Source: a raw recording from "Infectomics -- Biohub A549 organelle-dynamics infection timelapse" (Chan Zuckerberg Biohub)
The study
Live A549 human lung adenocarcinoma cells carrying fluorescent reporters are imaged in 3D over time on Mantis, a microscope combining label-free and light-sheet fluorescence imaging. Three conditions were filmed with this marker, 81 fields each: uninfected, dengue virus (MOI 5) and Zika virus (MOI 5).

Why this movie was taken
It is one of many fields collected to record cells over time with and without virus; it was not chosen for what it shows and may be uneventful. This field is from the dengue well, B3. Left: fluorescence, green = CAAX-mScarlet (plasma membrane), magenta = H2B-IFP (nucleus). Right: label-free phase of the same field, one plane. No channel reports which cells are infected. There are 11 frames, 120 min apart, from 5 h to 25 h after infection (taking the archive's 'hours post perturbation' as the first frame); 0.260 µm per pixel. Fluorescence is a projection that may not span the cells' whole depth, reduced in size, with gamma 0.7; the brightest parts can saturate. Bleaching, drift and focus are uncorrected. Fields of one well can overlap, so they are not independent replicates.

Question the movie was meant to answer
What, if anything, changes in the cells' shape, membranes, nuclei and label-free texture over this period in the virus-exposed well?

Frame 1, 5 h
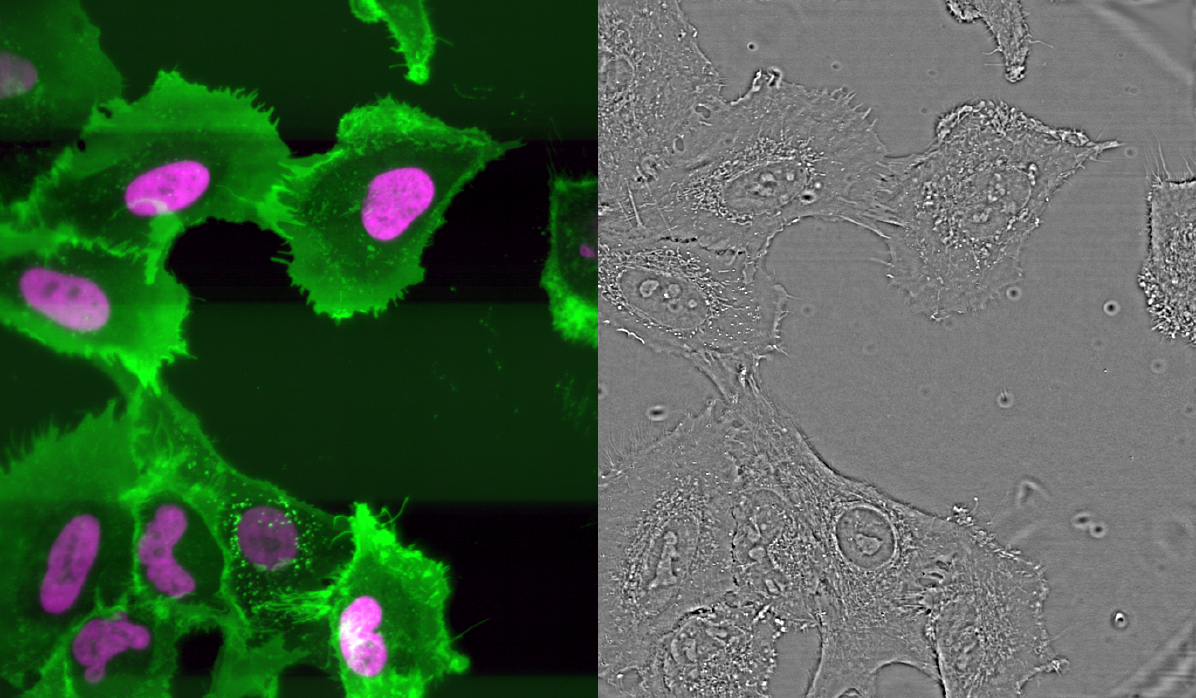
These A549 cells are flat, adherent lung epithelial cells that crawl by pushing out actin-driven lamellae and hold on through adhesions. CAAX-mScarlet is anchored by its lipid tail to the inner face of the plasma membrane and also reaches recycling and endosomal membranes. H2B-IFP marks chromatin. Dengue is known from other work to enter by endocytosis, fuse from acidified endosomes, and translate and copy its RNA on remodelled ER, so its early work in the cytoplasm is invisible to both reporters. The experiment asks whether that hidden programme eventually alters cell shape, membranes, nuclei or texture.

At 5 h the cells look healthy and well spread, in a sparse sheet with open substrate. Their margins carry fine spikes, probably filopodia and retraction fibres, and neighbours touch through interdigitating edges. Nuclei are in interphase, with dark gaps in H2B matching the nucleoli seen in phase; granular organelles cluster around them. Several lower cells have indented or lobed nuclei, common in this cancer line. One of their neighbours has a rounder, H2B-dim nucleus ringed by CAAX-bright puncta, probably endosomal or lysosomal vesicles. Such variation is not evidence of infection, and stepped background makes brightness comparisons between cells unreliable.

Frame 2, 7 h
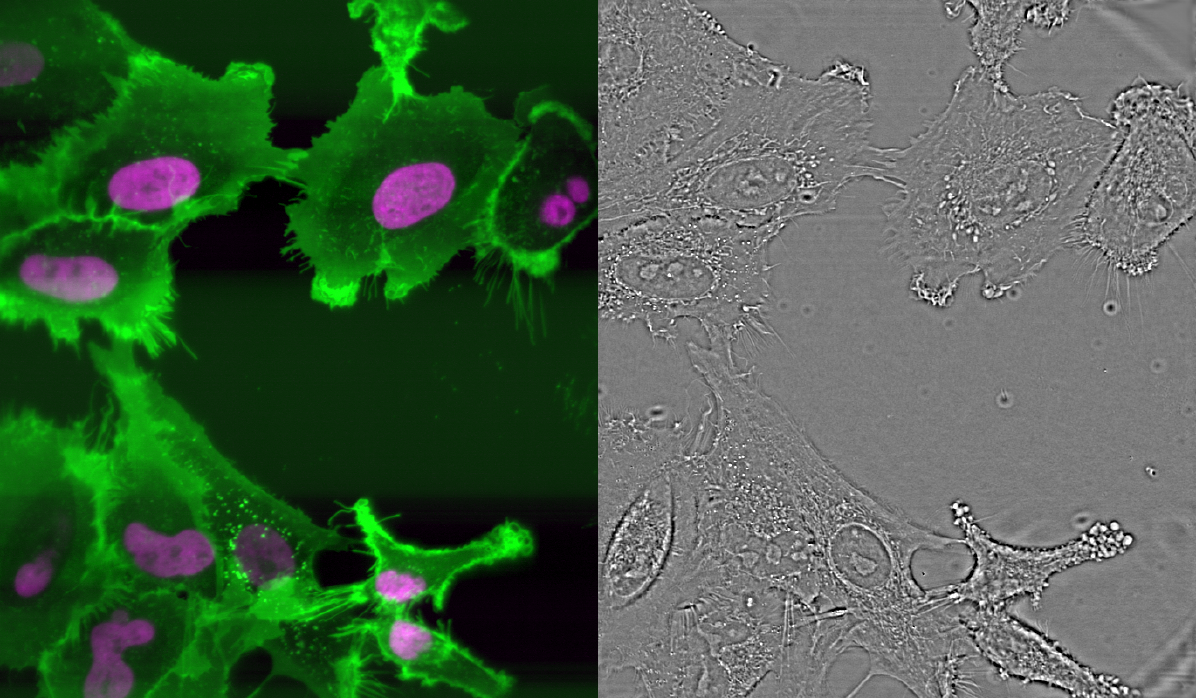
The sheet is mainly rearranging through crawling, and one cell has probably divided. Where a single cell with an indented nucleus sat at the lower right, two narrow, thick cells now lie side by side, each with a smaller H2B nucleus. Daughters re-spreading after a mitosis that fell between frames would explain this best, although a neighbour moving in is possible. One sends out a long arm whose CAAX-bright tip is blebbed or ruffled, as newly divided cells often do.

The cell at the right edge has crawled up against its neighbour, pulling out long retraction fibres where it withdrew; its nucleus has two unequal parts, lobed or fragmented. That neighbour has broadened and extends two ruffling lobes into open substrate. At the lower left, a lens-shaped, high-contrast body now replaces the flat nuclear region, and H2B there is dim and partial, perhaps because the cell is thickening beyond the projection.

The punctate cell keeps its vesicles. Nothing here points specifically to dengue.

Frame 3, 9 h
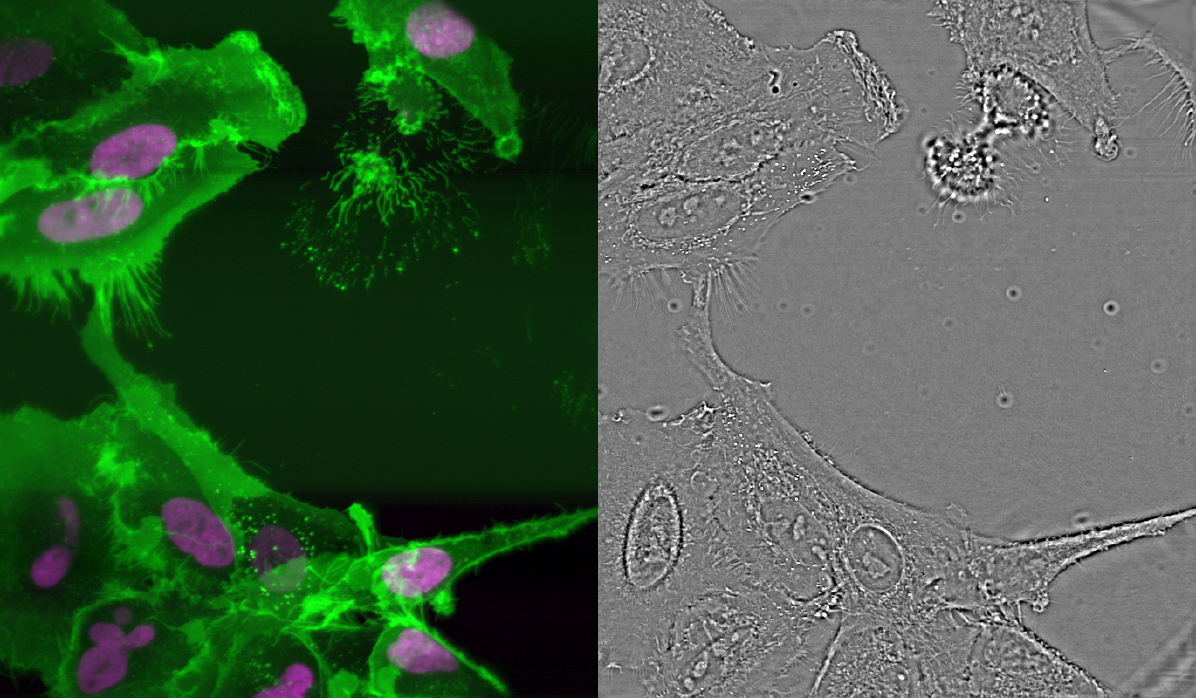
The broad cell in the upper middle has pulled in its margins, most probably to divide. Its flat lamella is gone, and CAAX-mScarlet marks a radial halo of retraction fibres over much of its former footprint, with beads at many tips where adhesions probably held the membrane. In phase, two compact, high-contrast, touching bodies sit at and above the centre of the halo, fitting daughters in late cytokinesis. Almost no H2B is seen there, perhaps because the chromatin lies above the projection, so rounding and shrinkage through death remain possible; re-spreading would decide.

The presumed daughters at the lower right have flattened, with larger nuclei, and one extends a long process, which supports the earlier division. The right-edge cell has left the spot it held, leaving faint membrane traces. Beside the gap, the upper-left cell pushes a ruffled front toward the space.

The lens-shaped body and incomplete H2B at the lower left persist, as do the vesicles of the punctate cell. Nothing here indicates dengue.

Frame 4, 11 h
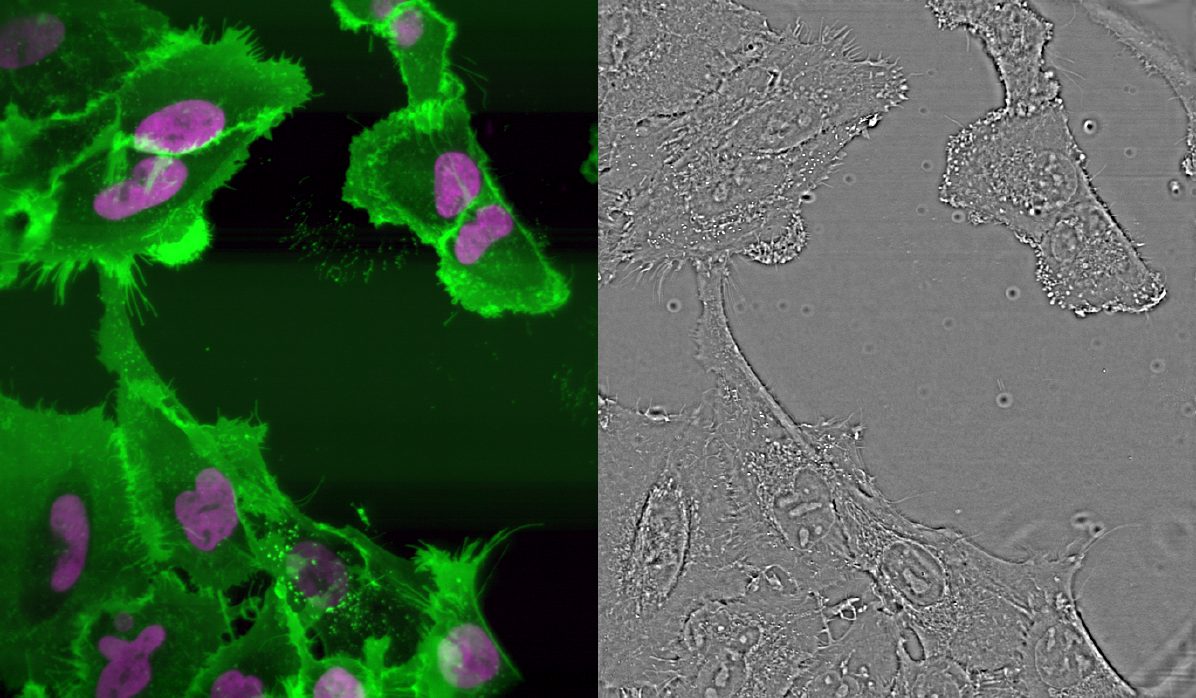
The rounded cell has completed a division. Two flat daughters now lie beside its old footprint, with neighbouring interphase nuclei and a CAAX-mScarlet-rich border between them. Their re-spreading and full H2B signal argue against death and suggest that the missing chromatin at 9 h lay above the projection. The daughters have rebuilt ruffled, spiny margins, probably by renewed actin-driven protrusion and adhesion. They spread away from the outer part of the retraction-fibre halo, where beaded membrane remnants stay stuck to the substrate. The neighbour above them has narrowed and drawn back.

At the upper left, the broad ruffled front has become a thinner, spiky edge, while the cell below pushes out a thick, CAAX-rich lobe, probably a ruffle or cluster of blebs. The long arm at the lower right has been withdrawn.

The lower-left nucleus again shows continuous H2B, with a less sharply outlined lens in phase, so its earlier partial signal was probably due to height or focus. The punctate cell keeps its vesicles. Division and motility continue in this dengue-exposed well, with no clear cytopathic change.

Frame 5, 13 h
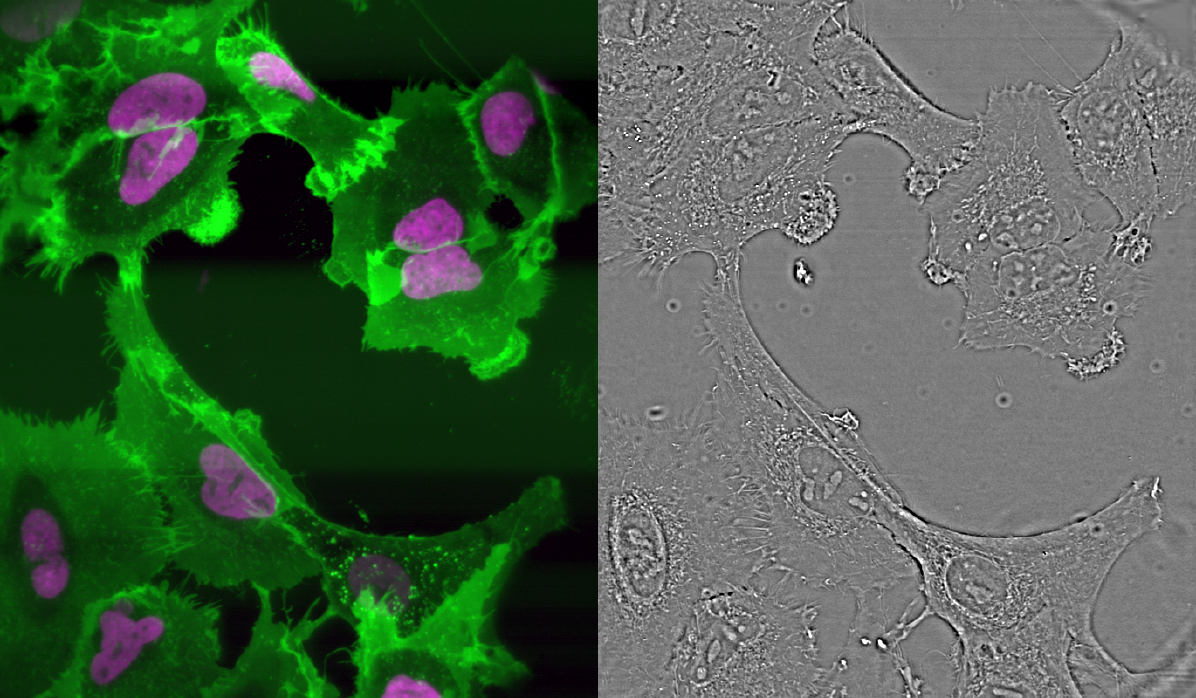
The two daughters in the upper middle have kept spreading since division and are rejoining their neighbours. Their lamellae now cover most of the beaded retraction-fibre remnants, leaving a few at the left margin, so they are re-entering the mother's old footprint. Their nuclei look broader, with several dark H2B gaps matching nucleoli in phase, as expected in interphase. A CAAX-mScarlet-rich angular patch beside the lower nucleus is probably overlapping membrane.

A cell from above, perhaps the earlier narrow neighbour or another that has crawled in, now bridges the daughters and the upper-left group, meeting the daughters with a ruffled edge. Another cell has arrived on their right. The upper-left cell's thick lobe persists, and one daughter has a similar one, fitting ruffling.

The punctate cell keeps its vesicles and now extends a broad process into open substrate. Its smooth concave margin suggests tension between adhesions. The lower-left nucleus is a single body with a tight waist, folded rather than fragmented. The budded nucleus beside it has a separate H2B-dim sphere, about 5 µm across and present since the start, probably a micronucleus. Nothing specifically suggests dengue damage.

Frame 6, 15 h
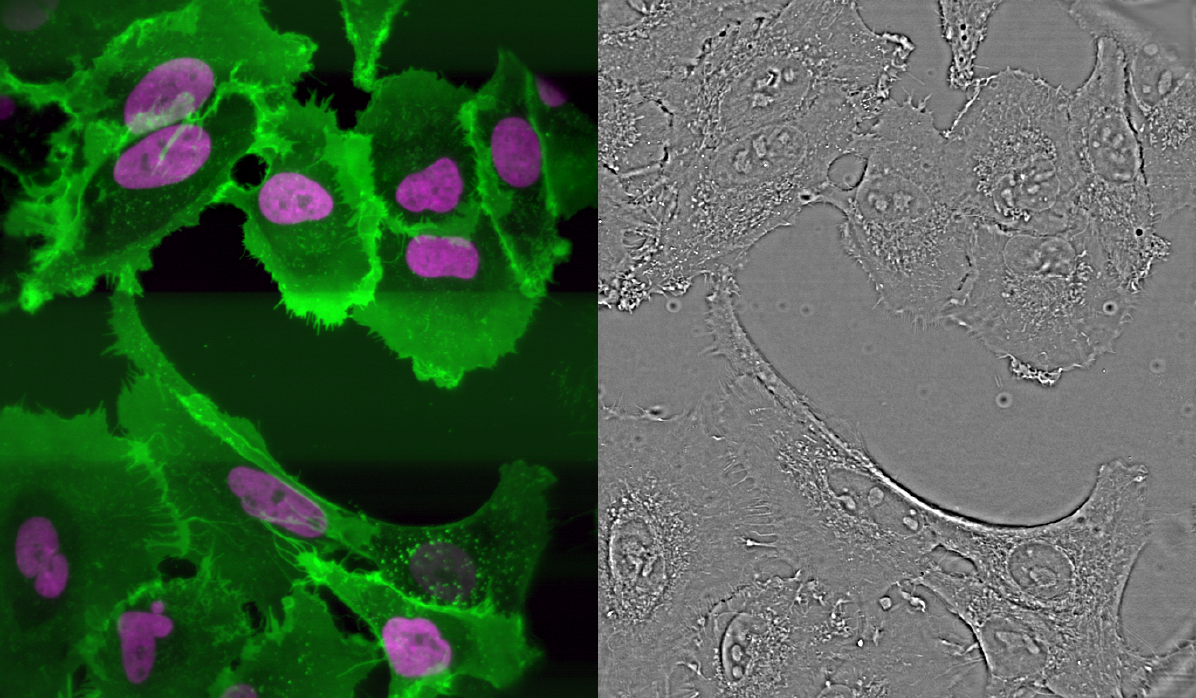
The bridging cell has crawled down into the gap and flattened there, so the upper sheet is now closing up by migration and spreading rather than division. Its nucleus, stretched at 13 h, is now oval and lies about 33 µm below its earlier position, probably relieved of squeezing as the body spread. A spiny leading margin faces the open substrate, and CAAX-mScarlet is strong along its border with the daughters, where their edges probably overlap. A small round opening remains where it meets the upper-left group.

The two daughters have moved their nuclei apart and keep interphase texture; the angular membrane patch is gone, fitting transient overlap. The upper-left cell has lost its thick lobe, which supports a reversible ruffle, and its neighbour spreads into the vacated space.

Below, the lobed nucleus has elongated along the concave edge, probably under tension. The punctate cell keeps its vesicles and dim H2B, its process now shorter and broader. Beside the budded nucleus, the dim H2B sphere has been replaced by a smaller, much brighter body. A micronucleus whose envelope ruptured and whose chromatin collapsed would explain this, since micronuclei in cancer cells rupture often and irreversibly [PMC8080619], although the projection cannot show rupture. Nothing points specifically to dengue.

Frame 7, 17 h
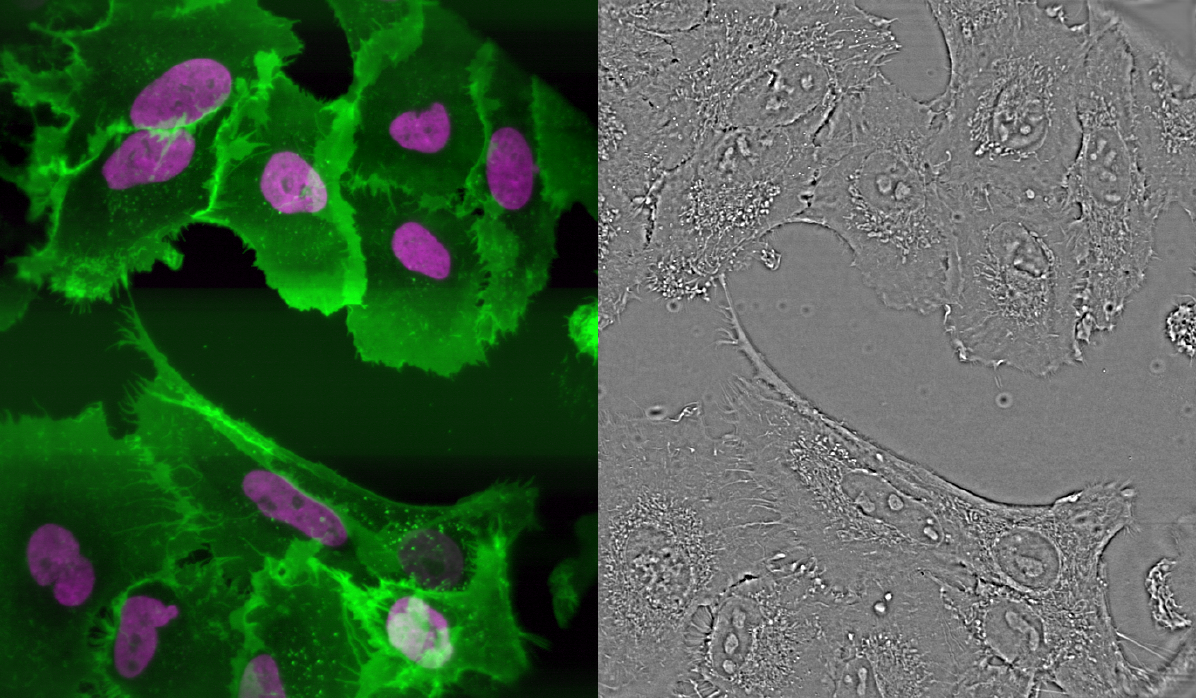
The upper group is sealing into a continuous sheet. The small round opening between the bridging cell and the upper-left group has closed, and a straight, CAAX-mScarlet-rich border now runs where they meet, fitting edges that have met and overlapped, perhaps with new junctions. The border with the daughters is also a broad, strong band, probably stacked lamellae. The daughters' nuclei have separated further, the upper one spreads into the gap above, and the lower one has lost its ruffled lobe.

Below, the long cell's tip has shrunk to a thin tether with spiky side branches, probably retraction fibres left as it withdraws along the concave edge. The punctate cell's process has narrowed; its nucleus remains H2B-dim and its vesicles now gather mainly beside and above it. The small bright H2B body stays against the edge of the budded nucleus, whose main part keeps smooth outlines and nucleoli, arguing against progressive nuclear fragmentation. The lower-left nucleus has broadened but remains single and notched.

Two coarse-textured, CAAX-positive bodies have appeared at the right edge; they could be rounded or blebbing cells, or ruffled margins entering the field. Dengue cannot be assigned as the cause.

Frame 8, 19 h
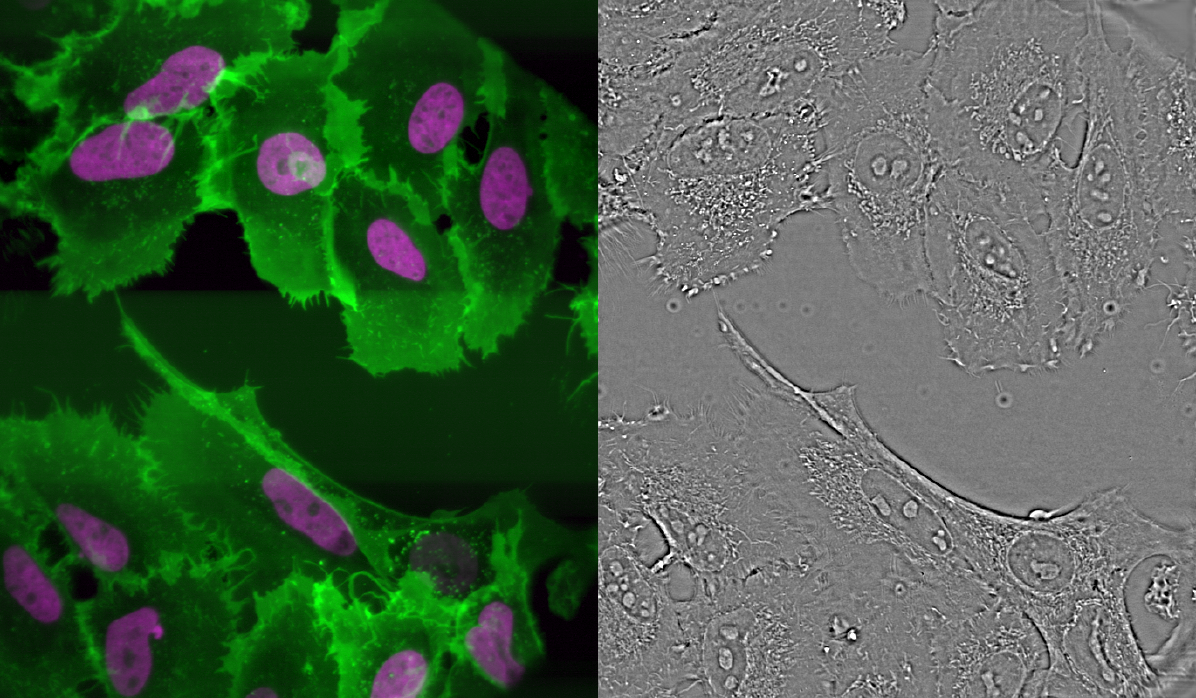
The lower-left cell has very probably divided: its single notched nucleus of about 260 µm² has been replaced by two of about 180 µm² each, both with nucleoli, separated by a CAAX-mScarlet-edged cleft with small openings. No mitotic figure was caught, so rounding, division and re-spreading must have fitted between frames.

An additional lobed nucleus has appeared below the punctate cell. It is dimmer in H2B than the bright nucleus that was already there and is nearly as large, so its cell more likely crawled in than arose by division. Long, curled membrane fibres lie between these cells and the long cell, probably left where margins drew apart.

The upper-left cell has replaced its ruffled lobe with a broad, spiny lamella, and its nucleus has broadened. The bridging cell and daughters overlap less, their broad membrane band now thinner, while small openings have appeared between the daughters and the cell on their right. The sheet is therefore still remodelling its contacts.

The punctate cell extends a lamella around the coarse body at the right edge, while the upper body has given way to a spiky margin, perhaps a re-spreading cell. Dengue-specific damage remains unproven.

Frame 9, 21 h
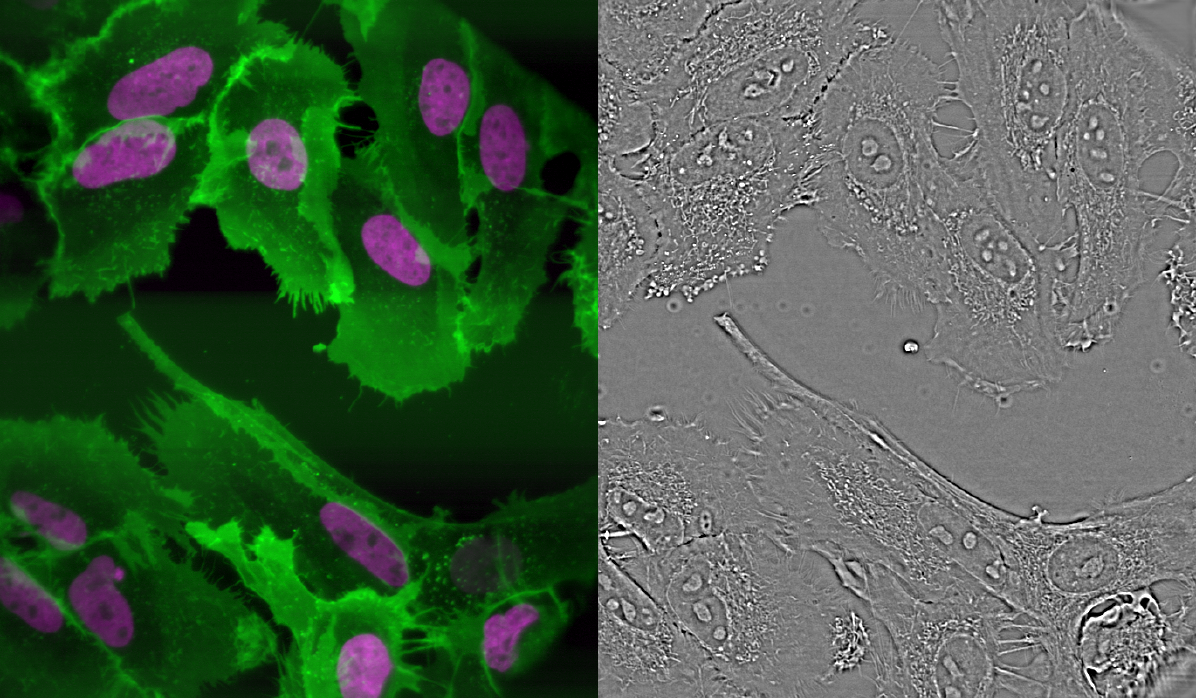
The cells are loosening and remaking contacts by crawling. The bridging cell has narrowed and drawn back from the upper daughter, leaving openings spanned by thin CAAX-mScarlet strands, probably retraction fibres or persisting adhesions. The lower daughter keeps a broad lamella facing open substrate.

Below, the CAAX- and H2B-bright cell that has lain beneath the punctate cell since 15 h has shifted sideways and now pushes a thick, CAAX-rich arm between its neighbours. Gaps crossed by fibres have opened beside it, and the curled membranes there are gone. The long cell's nucleus has moved about 17 µm along the taut concave edge, away from its thin process and toward the punctate cell, continuing its earlier direction.

A large, coarse, high-contrast body now coincides with the lobed nucleus at the lower right. CAAX closes around that nucleus as a compact rim, and its folded H2B covers about a fifth less area than at 19 h, so this cell is probably rounding and may be dying; the earlier neighbouring body could also have moved over it, and no clear mitotic figure is seen. The punctate cell keeps its vesicles and dim nucleus, and the small bright H2B body still touches the budded nucleus. One ambiguous body does not establish dengue damage.

